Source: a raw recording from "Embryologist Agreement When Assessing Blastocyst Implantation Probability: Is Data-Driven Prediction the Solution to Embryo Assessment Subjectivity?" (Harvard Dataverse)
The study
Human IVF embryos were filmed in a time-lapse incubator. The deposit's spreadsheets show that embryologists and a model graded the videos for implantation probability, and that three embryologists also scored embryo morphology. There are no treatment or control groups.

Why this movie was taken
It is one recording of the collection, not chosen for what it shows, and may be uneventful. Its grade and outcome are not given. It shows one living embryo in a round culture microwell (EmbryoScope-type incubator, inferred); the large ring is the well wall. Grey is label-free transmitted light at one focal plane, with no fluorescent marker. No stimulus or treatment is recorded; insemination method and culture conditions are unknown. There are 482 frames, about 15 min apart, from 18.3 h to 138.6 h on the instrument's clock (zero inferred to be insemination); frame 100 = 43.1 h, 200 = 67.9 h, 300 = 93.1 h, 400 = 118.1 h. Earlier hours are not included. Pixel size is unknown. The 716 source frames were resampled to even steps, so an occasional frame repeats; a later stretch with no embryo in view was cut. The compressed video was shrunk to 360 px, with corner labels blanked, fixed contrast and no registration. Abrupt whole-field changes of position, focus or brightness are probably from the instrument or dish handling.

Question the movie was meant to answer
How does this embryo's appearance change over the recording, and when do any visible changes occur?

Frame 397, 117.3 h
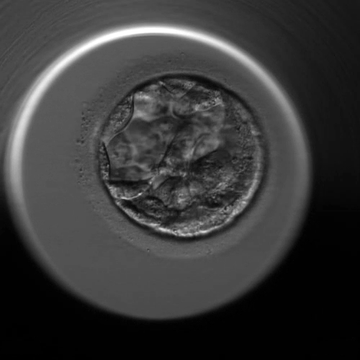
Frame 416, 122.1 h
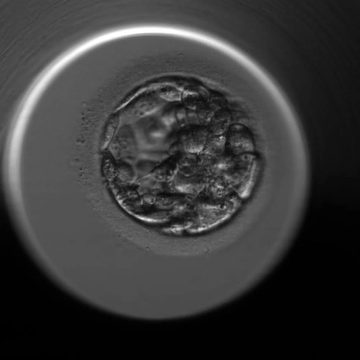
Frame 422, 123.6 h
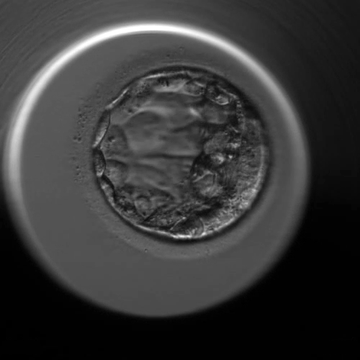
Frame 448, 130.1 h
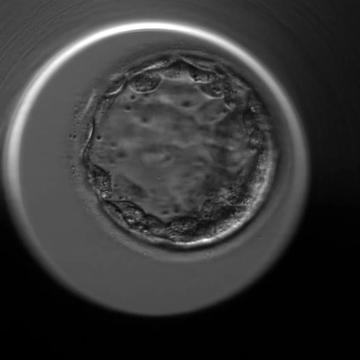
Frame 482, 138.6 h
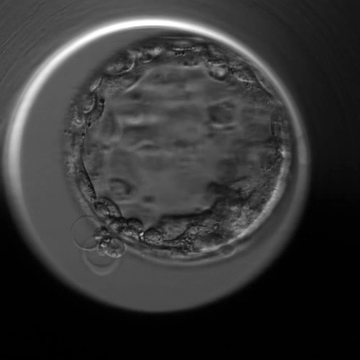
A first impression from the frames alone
Clear spheres leave a narrow zona gap without emptying the blastocoel. Seen: at 138.6 h thin-walled, nearly transparent spheres and smaller granular bodies lie outside the lower-left zona, with rounded cells packed inside, while the cavity remains broad. The notes date a track to 131.1 h and sudden vesicle swelling to 136.3 h. Inference: sealed blebs or swollen cells are escaping, with the packed cells possibly plugging the gap. This differs from a broad epithelial bulge. An injection track, dying cells or local zona digestion are possible and insemination records are missing.

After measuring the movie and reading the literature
Embryo squeezes clear blebs through a pinhole
One swelling human embryo pushed a little material through a narrow hole in its shell, lost it from view once as the embryo clearly shrank, and five hours after the first sign blew out clear bubbles at the same spot while staying inflated.

What cannot be tested comes first: there is no dye, focal stack or insemination record, so what the vesicles are and what made the hole remain inference. The size coupling rests on one embryo and one contraction above noise.

By 130 h this human blastocyst stretches its shell. At 131.1 h a thin straight line crosses the lower-left zona with bright beads at its outer end. Granules fixed in the shell show the same place was in view from the start; no track was seen in the earlier frames sampled, though this compressed video could hide an empty slit.

The beads are gone at 131.6 h, as the fitted radius falls from 107.3 to 103.9 and then 101.8 px. They return at about 133.6 h at 107.5 px and are lost again at 134.3 h with a 0.8 px dip, close to the 0.6 px noise. Against a strict size gate, frames at 107.2-107.3 px lack the beads while 106.7 px has them, a 0.9 px dip at 135.3 h leaves them in place, and an automatic detector confirmed only the brightest frame. Push-out and withdrawal with embryo size is a suggestion.

The ballooning is unambiguous. Between 136.05 and 136.55 h a clear flask with a neck to the gap becomes a sphere about 17 px in radius; a second vesicle with a granular core grows beside it. The cell just inside the gap rounds up. The embryo stays at 111-112 px to the end. The vesicles are outside the shell but have not left.

I think outer cells are being forced into a pinhole and blebbing, about 65% likely. An intact cavity is seen, but it cannot prove sealed vesicles: one sphere holds about 0.35% of the embryo's volume, so filling it from the cavity would be undetectable. A small ordinary hernia remains possible. A needle track is my leading guess for the hole, untested.

Of three other embryos, one (GYYR_115) shows a comparable but blurred bulge without collapse; none shows the large clear spheres. CHNM_457 has edge material but contracts. GTMU_463 shows none. All end earlier.

The record does not mention this and the paper could not be found. The nearest opened result is in mouse: through a drilled 5 micron hole some trophectoderm cells emerged, emergence stopped, and the blastocyst kept expanding (PMC5911372). This is one well-timed human case of a known kind. Focus changes could explain faint bead flicker, but not the necked vesicles that last ten frames.

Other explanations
1. Small cavity-connected trophectoderm hernia, i.e. ordinary early hatching (about 20%). For: the neck at 473. Against: the first clear sphere keeps about one radius for 1.5 h while others arise separately with granular cores, and no epithelial lining is resolved. The volume argument does not exclude it.
2. Dying cells, fragments or polar-body debris expelled passively (about 13%). For: ghost-like clear spheres and granular bodies; rounded cells inside. Against: material goes and returns at one site. The polar body seen nearby at 18 h was not traced.
3. Optical rings, external debris or focus effect (<2% for the vesicles). Against: neck, overlapping outlines, stable field, fixed zona landmarks. For the faint on-off beads alone a small tilt or focus change as the embryo contracts is more possible (about 20%).
Origin of the hole, separately: needle track about 50%; local zona digestion or stretch rupture about 35% (for: thinned, stretched zona and no earlier track; against: straight, narrow line); laser or biopsy hole about 10% (against: a 10 micron-type hole as in PMC3606362, a check, should have shown; none seen).

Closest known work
Nearest opened: PMC5911372, mouse parthenogenetic embryos with a ~5 micron pipette-drilled zona hole. Some trophectoderm cells came out of the breach at 96 h but did not keep emerging; the blastocyst kept expanding and broke out elsewhere. Same: limited escape through a pinhole with the blastocyst still expanded. Different: mouse, known hole; the passages read do not describe clear spheres or withdrawal on contraction. Left as new: human, sudden clear ballooning timed to within 30 min, and one return of material after contraction.
PMC3606362 (opened by keyword): 10 micron laser holes in mouse; more start hatching, more become entrapped; no vesicles in the passages read.
PMC6334947 (opened by keyword): human thawed blastocyst time-lapse of expansion, contraction and hatching; no pinhole extrusion in the passages read.
PMC8967278 (opened by keyword): trophectoderm cells pushed through a small laser opening by injected medium, for biopsy.
PMC5383253 (abstract only): mouse 8-shaped hatching, a larger hernia.
Escape of trophectoderm through needle tracks after sperm injection is remembered general knowledge, not verified in print here.

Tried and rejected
Rejected: a sharp size threshold for extrusion, because ranges overlap and the 469 dip had no effect. Rejected: intact cavity as proof of sealed vesicles (no power, see volume argument). Hough circles for embryo size were unstable and replaced by a robust boundary fit, which still has imperfect outlier points. An automatic bead signal clearly flagged only frame 453 before ballooning (43.6, other frames <=4.5, with 452 at 2.4), so it failed to confirm the by-eye on/off series. Hough circles on the spheres were unreliable and replaced by a radial edge search. Circle fits in GYYR_115 swung from 81 to 106 px because half the embryo lies over the rim. Sampled earlier frames show no track. Blind rescoring, detrended statistics and the source's full-resolution frames were not tried.
Could processing create it? The single focal plane can make thin beads fade or appear. Resampling can repeat or skip a frame, so event times are good to about 15 min. 500-to-360 px shrinking and compression can hide a 1-2 px slit. None of these would create necked vesicles lasting 10 frames. No projection was used; averaging was used only for the search before 452.

